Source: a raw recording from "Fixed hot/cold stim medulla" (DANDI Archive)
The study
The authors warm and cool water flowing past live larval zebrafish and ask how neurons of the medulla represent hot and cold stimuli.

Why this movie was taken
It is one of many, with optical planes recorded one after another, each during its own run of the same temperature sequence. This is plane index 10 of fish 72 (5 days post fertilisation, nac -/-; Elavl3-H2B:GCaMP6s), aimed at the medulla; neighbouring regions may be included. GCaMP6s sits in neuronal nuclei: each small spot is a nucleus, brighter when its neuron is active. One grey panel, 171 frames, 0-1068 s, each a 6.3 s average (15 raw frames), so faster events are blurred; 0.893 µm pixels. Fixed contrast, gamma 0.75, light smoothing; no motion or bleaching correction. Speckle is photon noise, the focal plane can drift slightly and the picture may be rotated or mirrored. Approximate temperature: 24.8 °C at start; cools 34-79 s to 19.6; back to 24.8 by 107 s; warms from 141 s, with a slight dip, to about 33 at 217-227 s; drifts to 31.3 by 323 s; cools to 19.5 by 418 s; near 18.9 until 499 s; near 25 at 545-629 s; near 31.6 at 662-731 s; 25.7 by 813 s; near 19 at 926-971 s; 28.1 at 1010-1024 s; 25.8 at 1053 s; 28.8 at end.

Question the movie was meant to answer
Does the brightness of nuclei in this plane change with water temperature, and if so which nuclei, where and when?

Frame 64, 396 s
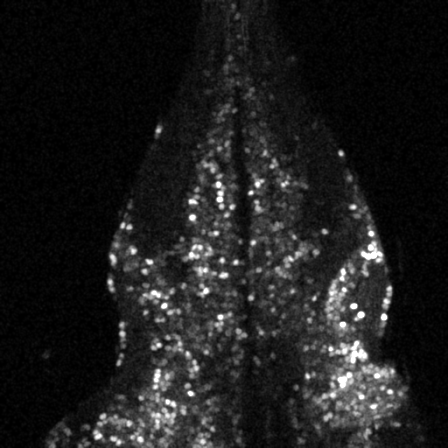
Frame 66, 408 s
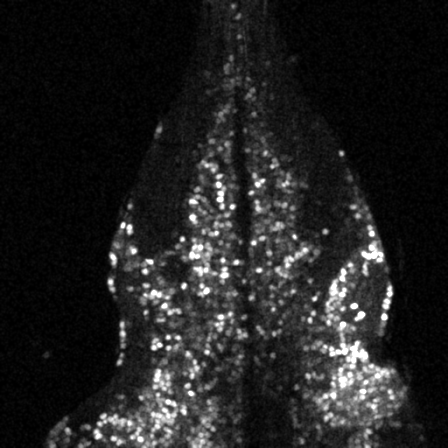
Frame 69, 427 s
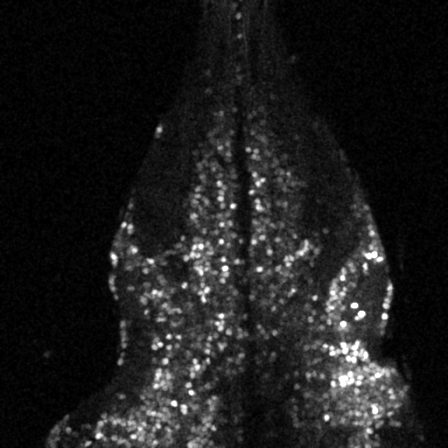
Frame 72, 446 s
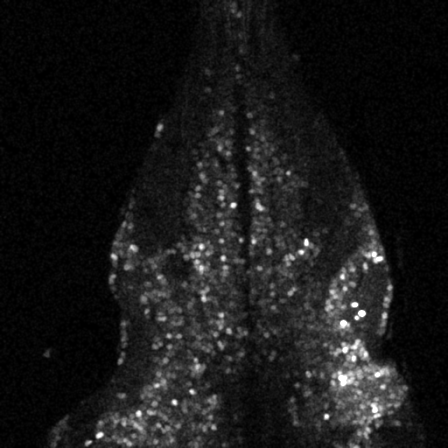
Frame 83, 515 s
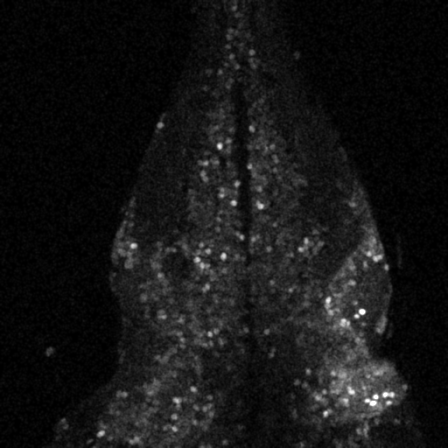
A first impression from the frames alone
One nucleus rises after cooling ends and holds a plateau while its neighbours fade. Seen: it brightens from about 421 s, once the water is already coldest, holds a plateau from 433 s as neighbouring row cells and the columns fade to about a third, then halves between 503 and 515 s on rewarming. It again holds a plateau through the second cold hold (to 967 s) and is dim by 999 s. Most cells here appear to follow falling temperature or to adapt, so this cell has opposite dynamics. Inference: it may carry absolute cold or integrate cold input, or be released from inhibition as phasic neighbours go quiet.

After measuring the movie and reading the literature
Some cold-responsive neurons stay on during cold
In a young zebrafish's hindbrain, one neuron stays bright for as long as the water is held cold while most cold-responsive neighbours fade, but it belongs to a recurring minority, and its late start is clear in only one of three coolings, when the imaged plane had also shifted.

The late rise in the title is seen in one of three cold episodes. In the first dip the nucleus climbs while the water cools, and in the third it reaches about two thirds of its hold level before cooling ends. Only after the long warm period does it wait. The cell is not alone either: 43 of 284 cold nuclei in this plane are sustained by the same criterion.

The rest stands. The nucleus goes from 0.40 at 420 s to 0.80 at 433 s, stays bright through the hold, and collapses within about 20 s of rewarming, while its surroundings stay flat. The display clips its core, flattening the top, but an annulus outside the core shows the same plateau with a slight sag. The second hold repeats it.

Temperature moves the tissue, so a cell could seem cold-driven by entering focus. At equal similarity of the surrounding tissue to the hold, the nucleus is 0.66 below 20.5 °C (three frames) and about 0.1 above 24 °C (eleven frames); similarity adds little once cold is included. Predicting each cold episode from the others, absolute cold explains 76% of variance and cooling rate 18%. The simplest reading is a neuron reporting how cold it is. Long integration is not needed.

Sustained cold nuclei occur in all five other movies, three fish in total, without a shuffled null. The picture of a mainly rate-following population is not general: in this plane 54 of 313 nuclei favour absolute cold, 100 rate and 118 neither, but in the other two fish absolute-cold cells outnumber rate cells.

The single late onset is unresolved. The local tissue looks least like the hold at 402-420 s, and a spot six pixels away dims as the cell appears; stable nuclei lose about a quarter of their contrast. Small axial movement would do this. Yet activity moves these scores too, late cells lack extra phasic neighbours, and similarity to plane 11 has not dropped when the rise begins. Release from inhibition is untested causally, and phasic activity gets a positive weight, not a negative one.

Averaging over 6.3 s blurs fast events but cannot make an 80 s plateau; fixed contrast explains the clipping; absent motion correction could have made the lag.

Mouse cortex already shows transient and delayed, sustained cool neurons (PMC9946826). I found no source paper or zebrafish report in ten searches. This is a new case of a known kind. Repeated holds after short and long warm periods, imaged volumetrically with a structural red channel, would settle the lag.

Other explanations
(1) Axial displacement makes the single late onset: about 0.5 for the lag. For: masked local similarity to hold 1 falls to 0.60-0.64 at 402-420 s and is 0.74-0.82 at 433-446 s as the cell appears; a spot 6 px away is bright at 408-420 s and gone by 446 s; residual shift 0.75-0.9 px; stable nuclei have 25-30% less contrast. Against: activity alters these scores; plane 10 still looks plane-11-like at 420-433 s when the cell is already rising; late cells lack extra phasic close neighbours (4/10 v 42% of 53).
(2) Axial displacement makes the whole cold response: about 0.07; contradicted by matched-similarity frames, though the fall at 508-521 s does coincide with a falling similarity.
(3) Disinhibition when phasic cells fade: about 0.12. For: low signal at 389-414 s and a small dip near 929 s. Against: phasic mean gets a positive, not negative, weight (+0.11), and both rise together in two episodes.
(4) Integration of cold input: about 0.1; filters of 0-6 s beat longer ones and decay on rewarming is fast.
(5) Saturation plateau only: under 0.05; annulus. (6) Global gain or bleaching: about 0.03; flat ring. (7) Motor or arousal state: untestable here.

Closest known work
PMC9946826 (opened, passages): nearest. Mouse cortex cool neurons are transient, short-latency or sustained, delayed-onset; transient ones fail with slow onsets, sustained ones do not; ascribed to afferent input. Same: transient versus sustained cool responses. Differs: mouse cortex, about 10 s stimuli, and cooling encoded there relative to the starting temperature. Left as new: only that a sustained cold response is seen in zebrafish hindbrain nuclei over 80 s holds.
PMC13171105 (opened by keyword): cold-selective lamina I projection neurons in mouse; the passage returned does not bear on sustained central coding.
PMC10624821 (abstract only): Drosophila second-order ON transients independent of absolute temperature; analogue of the phasic class.
PMC7993995 (abstract only): mouse parabrachial neurons responding to sustained but not acute noxious stimuli; another modality.

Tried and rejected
Lateral drift: rigid shifts 0.5-0.8 px at 389-414 s, up to 1.4 px at 904-917 s when the cell is bright. Swap test for focal exchange: no enrichment. Same nucleus in plane 11: no strong hold response at the same coordinates, planes not mutually registered. Plane 10-11 matching: direction only, confounded by activity and contrast. Averaged late onset of the sustained class: rejected, since selection on event 1 favours low ramp values; with selection on event 2, held-out event-1 hold preference is 38-72% against 8-41% of all, and plane 10 is already as high at ramp end (0.218) as in the hold (0.226). Local focus as sole cause of the cold response: rejected.

